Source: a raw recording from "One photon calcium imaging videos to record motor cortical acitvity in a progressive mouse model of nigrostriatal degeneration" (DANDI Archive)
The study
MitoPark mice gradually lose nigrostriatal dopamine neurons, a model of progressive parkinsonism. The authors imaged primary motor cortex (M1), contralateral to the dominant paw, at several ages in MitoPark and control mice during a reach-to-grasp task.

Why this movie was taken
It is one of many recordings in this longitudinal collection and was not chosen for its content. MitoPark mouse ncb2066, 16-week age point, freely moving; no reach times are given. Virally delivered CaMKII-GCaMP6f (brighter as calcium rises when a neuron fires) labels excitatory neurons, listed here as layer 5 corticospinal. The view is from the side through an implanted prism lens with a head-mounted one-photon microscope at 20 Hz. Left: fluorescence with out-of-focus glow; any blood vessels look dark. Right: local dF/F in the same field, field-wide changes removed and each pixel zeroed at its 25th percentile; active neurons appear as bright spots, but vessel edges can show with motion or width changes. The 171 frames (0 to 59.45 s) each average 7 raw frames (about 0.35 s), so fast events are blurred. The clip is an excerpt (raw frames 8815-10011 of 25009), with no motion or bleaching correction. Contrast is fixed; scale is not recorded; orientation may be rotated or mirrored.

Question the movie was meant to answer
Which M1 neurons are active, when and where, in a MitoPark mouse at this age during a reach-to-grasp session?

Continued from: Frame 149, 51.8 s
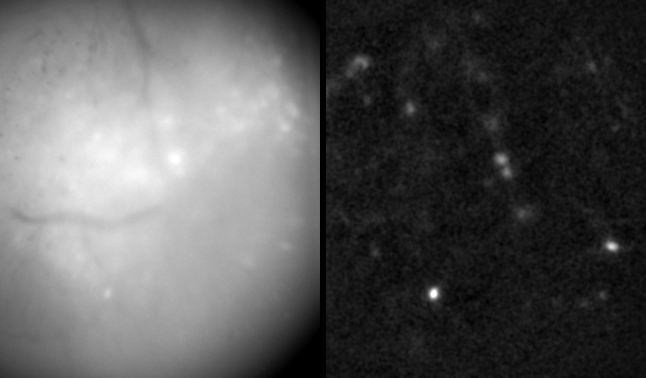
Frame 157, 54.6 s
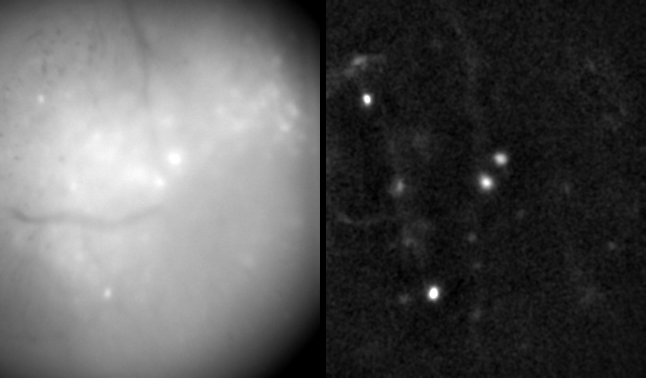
Several separated neurons are recruited within less than a second, then go their own ways. Between 52.1 and 52.8 s, an upper neuron silent just before fires abruptly, the arc above it flares, and the sustained soma beside the vertical vessel brightens again. A cell on that soma's vessel side, just visible at 52.1 s, also climbs. Shared input could trigger this near-joint onset.

The upper neuron saturates by 53.2 s and stands out in raw fluorescence, which rises for about 1.5 s and then falls by roughly a quarter by 54.6 s. It has therefore fired a burst of spikes that is already ending, although the saturated display still looks steady. The arc fades after 53.5 s, while the vessel-side cell overtakes the sustained soma by 54.6 s. That soma's brief renewed rise suggests a further burst. Its previous close partner and the soft glows fade, as does the far neuron, but the deep neuron remains saturated.

By 54.2 s, a soma between the vessels joins, with weaker foci below. Movement edges come and go at the far spots, but these compact signals persist without dark partners, favouring calcium.

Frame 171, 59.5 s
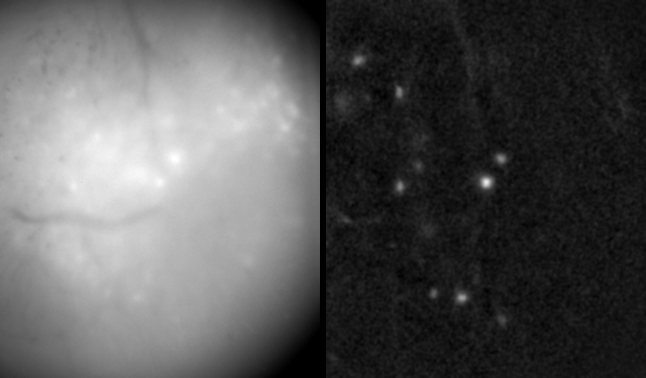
Two of the strongest neurons now wind down together while the vessel-side cell outlasts them, so even a near-saturated burst gives way without silencing the network. The upper neuron and the deep one are already declining in raw fluorescence as the interval opens. The display shows the fall only from about 55-56 s, and both are faint by 58.8 s. Both passed their raw peaks near 54 s although they began at different times, so they may have lost a shared drive, or the match could be coincidence. The vessel-side cell stays saturated until about 58 s, then dims slightly, as its long-active partner fades.

Recruitment continues close by. The arc contracts to a compact soma by 57.0 s, as a neuron below the upper one flares for about a second. Beside the fading deep neuron, an elongated signal appears at 57.7 s, then a displaced, stronger one at 58.8 s, so these are probably two cells. The soma between the vessels also strengthens again from 57.7 s. Local excitation or staggered inputs fit.

Across the excerpt, M1 activity stays sparse and rotating, with many of the same neurons returning for further bursts. Without reach times or a control mouse, neither behaviour nor dopamine loss can be assigned as its cause.

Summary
Excitatory M1 neurons integrate dendritic input and spike when it is strong enough. Calcium entry then brightens GCaMP6f, which fades as calcium is cleared, here halving in about 1 to 2.5 s after most bursts. Throughout the excerpt, a small, changing subset was active while most of the field stayed near baseline. The large vessel-side neuron looked constantly bright to about 13 s, but its raw fluorescence shows separate bursts near 0.3, 3.5 and 10 s with partial clearance between, then a decline to baseline. Many neurons returned for further bursts: the uppermost neuron over the first 12 s and again near 20 s, the deep neuron in bouts peaking near 22, 41 and 54 s, and one upper neuron in repeated bursts from 29 to 49 s. Some widely separated cells switched on together, as near 16-17 s, 42.3 s, 43 s and 52.5 s. Strong signals thinned near 26 s and 36 s before other cells restarted. By 59.5 s, the vessel-side cell beside the long-active soma was strongest. Shared input to some cells, plus separately timed inputs or local excitation, could explain this rotation.

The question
Partly. The movie shows where and roughly when neurons are active. Bright cells lie mainly around and between the two vessels, in the upper group and well below the horizontal vessel, with few far across the field. The frames at 0, 6.3, 18.5, 38.8 and 59.5 s show different active sets, with many cells recurring. It does not show which activity accompanies reaching, because no reach times are given. Averaging blurs fast events, display saturation hides bursts in the brightest cells, baseline subtraction can hide steadily active cells, and removing field-wide changes can hide shared activation. Corticospinal identity rests on the background. One MitoPark excerpt cannot reveal an effect of dopamine loss. Two control clips at the same age had about twice as many active spots, but fields, labelling and scaling differ, so this proves nothing by itself.

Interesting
1. Some neurons keep firing for seconds. The deep neuron's calcium climbed for about 5 s from 17 s, 2 s from 39 s and 4 s from 50 s, always at the same position. Its decay, halving in about 2 s, explains much of the remaining bright time, so brightness overstates spiking. Persistent input or raised excitability could explain the bouts, but long signals also appear in both control clips. Long bouts: fairly sure; cause: unsure. Compare raw rise times across ages and controls, with cell-attached recordings.

2. Some distant cells fire together. One far across the field and one well below the horizontal vessel brightened jointly at 2.4, 6, 8.4 and 11.2 s, after fading together from the start, then both stayed quiet. Their timing match far exceeds shifted data and does not follow tissue movement, so shared long-range input is likely. Near neighbours also fire in sequence, as at 10-12 s and 37-41 s, but a simple time-shift test found such sequences no more often than chance (33% of onsets against 36% expected). Pairing: fairly sure; a local chain: doubtful. Test with motion-corrected cell extraction over the full session, then stimulate thalamic input and single cells optogenetically.

3. A far cluster stays bright in raw fluorescence, yet often yields only movement edges in dF/F. These could be steadily active, indicator-overloaded or autofluorescent cells. Moderately sure of the pattern, unsure of the cause. Check nuclear filling and GCaMP in histology, and calcium-independent fluorescence.

